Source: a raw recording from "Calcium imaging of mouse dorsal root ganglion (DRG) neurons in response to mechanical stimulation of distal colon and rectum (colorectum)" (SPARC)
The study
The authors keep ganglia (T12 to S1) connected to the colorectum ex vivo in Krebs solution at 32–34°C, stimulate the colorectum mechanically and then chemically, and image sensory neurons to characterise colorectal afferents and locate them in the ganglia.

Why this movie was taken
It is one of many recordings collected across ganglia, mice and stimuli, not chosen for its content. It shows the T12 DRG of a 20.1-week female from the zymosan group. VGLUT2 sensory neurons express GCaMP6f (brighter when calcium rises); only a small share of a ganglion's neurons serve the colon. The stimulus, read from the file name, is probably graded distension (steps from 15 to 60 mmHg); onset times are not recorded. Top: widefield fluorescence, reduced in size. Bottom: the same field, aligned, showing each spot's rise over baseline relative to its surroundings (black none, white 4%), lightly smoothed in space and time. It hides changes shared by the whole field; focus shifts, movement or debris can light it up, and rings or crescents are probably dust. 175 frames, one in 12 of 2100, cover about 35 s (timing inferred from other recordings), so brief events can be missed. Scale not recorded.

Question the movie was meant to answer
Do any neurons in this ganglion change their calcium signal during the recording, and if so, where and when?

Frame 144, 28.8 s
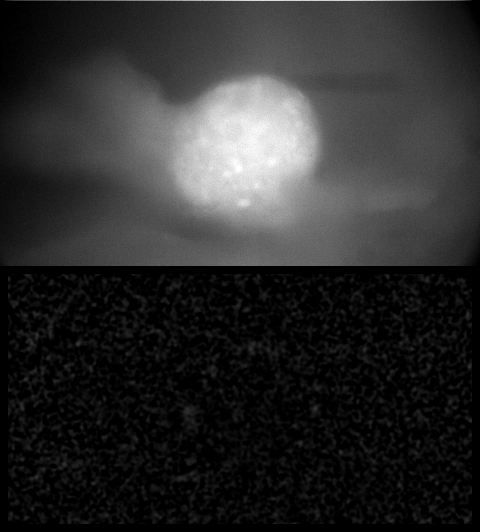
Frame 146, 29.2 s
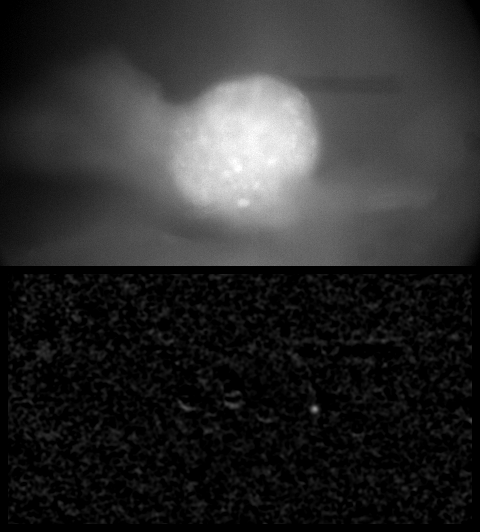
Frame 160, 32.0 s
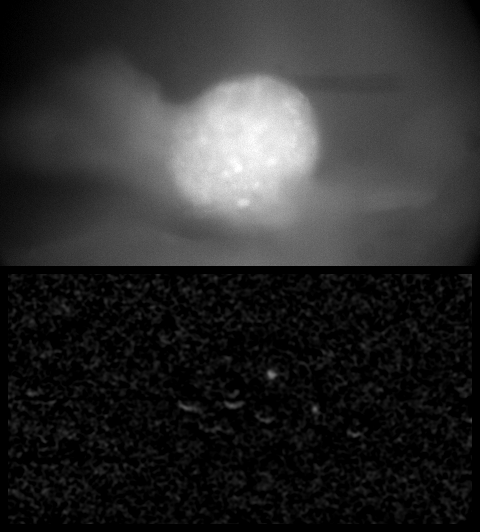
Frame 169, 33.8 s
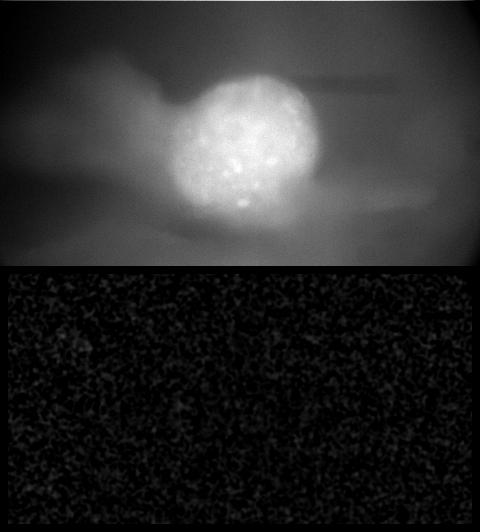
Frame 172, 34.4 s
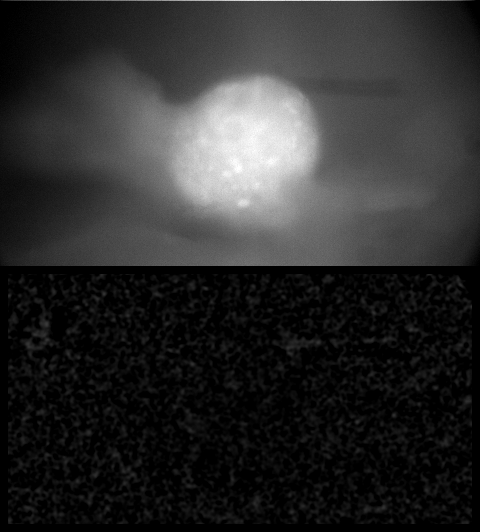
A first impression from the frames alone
Edge cell gives its largest signal at the largest displacement, then fades while the displacement holds. Frames: the round spot brightens as the ganglion shifts at 29.0 s. It keeps growing to about 2.3% near 30.4 s and is at the speckle by about 33 s, before the tissue returns. The dust arcs stay constant over this time, so movement alone does not give this time course. The cell shows no clear rise at the three smaller displacements. Inference: it could be a high-threshold, adapting stretch afferent recruited only at the top step. Against this, the same place also brightens at 7.4-8.7 s and 27.6-28.8 s with the tissue at rest, so a chance burst is possible.

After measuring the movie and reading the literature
A restless edge neuron, not clearly pressure-driven
A sensory neuron at the rim of one mouse ganglion gave its longest calcium burst during the strongest tissue shift, but that burst began before the shift, the cell also lit up twice before the first shift, and the top-step response was not seen in the one repeat run.

Cause is untested: no pressure log, no top-step repeats at one focus and no stimulus-free recording exist here.

The first reader saw a small neuron at the ganglion's rim light up when the tissue moved furthest, then fade while it stayed displaced. The picture is correct. Contrast rises to about 4% raw at 30.6 s (noise 0.39%) and has mostly gone by 33 s, while displacement lasts to about 33.7 s. Means in the four holds are 0.04, -0.02, 0.03 and 2.49%. No other rim position exceeds 0.99% in the last hold.

Movement is unlikely to explain it. Fixed dust slides about 1 px against the tissue at the top step; the spot keeps its centre. The same soma is active in 3 of 3 other recordings of this ganglion. Smoothing, alignment and frame skipping could blur timing but not make this spot.

The meaning is weaker. The bout starts 1.4 s before the top step; the step adds a distinct second rise. Of the cell's 9 bouts in four movies, 4 are in distension runs: 2 before the first step, 1 that runs from a gap through step 4, and 1 late in step 3 of the second run. The other 5, in shear movies, have no known stimulus time; one reaches the same raw peak, 3.99%. In the second run step 4 gives only 0.36%, where 30% of the first event should have given 1.13%. But that run is at another focus, and rim artefacts there are large in step 4 (SD 0.62%), so this null is weak.

Some link to distension remains possible. The top-step bout is the longest of 9 (5.6 s, next 2.8 s), and in 2 of 2 distension runs the largest bout overlaps a high step. Joint circular-shift p is about 0.026, but with steps chosen afterwards. Averaged over all four steps the cell is no more active than at rest. The fade need not be adaptation: a shear-movie bout decays with a similar fitted time, though both fits are poorly bounded.

I conclude, for this one cell, that it is a real, irregularly active neuron, one of whose bouts met the top step and may have been prolonged by it. A pure high-threshold adapting afferent is unlikely (about 10%).

The nearest paper, PMC7991386, describes the steps and a high-threshold class, but not this animal. Adapting noxious-threshold afferents and spontaneous ganglion transients are both in print. Nothing is clearly new. Next: repeated top steps at one focus with logged pressure, plus a long unstimulated recording.

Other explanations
1. High-threshold, adapting colorectal afferent (first reader), about 10%. For: silent in holds 1-3 of the main run, distinct jump at step 4, decay during the hold. Against: 2 bouts before any step, start 1.4 s before step 4, no clear step-4 response in Lyr1_2. There the cell averages 0.36-0.38% and adding 30% of the main event would give 1.13%. This null is weaker than it looks: the plane is defocused for this cell, and other rim positions in that hold scatter widely (SD 0.62, maximum 3.2%; 34% exceed the cell), so an opposite-sign artefact could mask a response. The smoothed panel shows no spot there.
2. Bursting cell modulated by distension or colon motility, about 32% (second part of my account). For: largest bouts overlap high steps in 2 of 2 distension runs; a tissue jerk at f40 falls in the f37-45 bout. Against: small n, post hoc, no pressure or motility log.
3. Movement, focus or dust artefact, about 2%. For: it lies 5 px from the edge, and rim artefacts do occur in Lyr1_2. Against: fixed centroid, round shape, beyond every other rim position in the main run, time course departs from displacement, active with still tissue.
4. Adaptation seen as decay: a bout simply ending predicts the same fall. Fitted decay is 2.06 s here and 2.05 s for a shear-movie bout (others 0.3-1.0 s; both slow fits hit the offset bound). Adaptation is not shown.
5. Mucosal or shear afferent: 4 and 1 bouts in the two shear movies, but shear onset is unknown; cannot tell.

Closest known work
Nearest: PMC7991386 (opened): same preparation, indicator, T12 and step protocol; defines high-threshold muscular afferents. Differs: HT class answers 30, 45 and 60 mmHg; no ongoing bursts in the passages read. What is left as new is only this one irregularly active cell in a zymosan female.
PMC6513768 (opened): same group, L5-S1; HT class, transients last 1-2 s, summation above 0.5 Hz. Differs: lumbosacral ganglia, evoked responses.
PMC6288476 (opened, review): splanchnic mesenteric afferents are often rapidly adapting with noxious distension thresholds; fits the proposed type; electrophysiology.
PMC6971316 (opened): splanchnic nerve response to 80 mmHg peaks then falls to a sustained level; whole nerve, not one soma.
PMC11017743 (opened): spontaneous GCaMP transients in L4 DRG in paw/joint inflammation models, silenced by lidocaine on the nerve; resembles the pre-step bouts, differs in organ and in vivo setting.
PMC12140901 (search abstract only): clustered firing of adjacent neurons after nerve injury; different cause.

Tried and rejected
Plain phase correlation for tissue movement: found almost none because the stack appears already aligned, so dust against tissue was used. Right-edge and top-edge tracking: too noisy. Lyr1_2 and Lyr2_2 as one recording at two depths: rejected, because the cell and its neighbours fire at different times relative to the steps. Other mice: hot spots in 20200826 follow four stepped holds and lie partly outside the ganglion, so they only check that dust reports the steps. 20200923 has a soma rising late, not clearly tied to a step. Processing: the bottom panel is smoothed in time and could smear a rise earlier, but the raw unsmoothed trace shows the pre-step start too. The prior alignment, our registration and the one-in-12 frame sampling (0.2 s) could shift small edge signals or hide brief spikes; they do not produce a round, fixed, 4% spot beyond all other rim positions in this run.

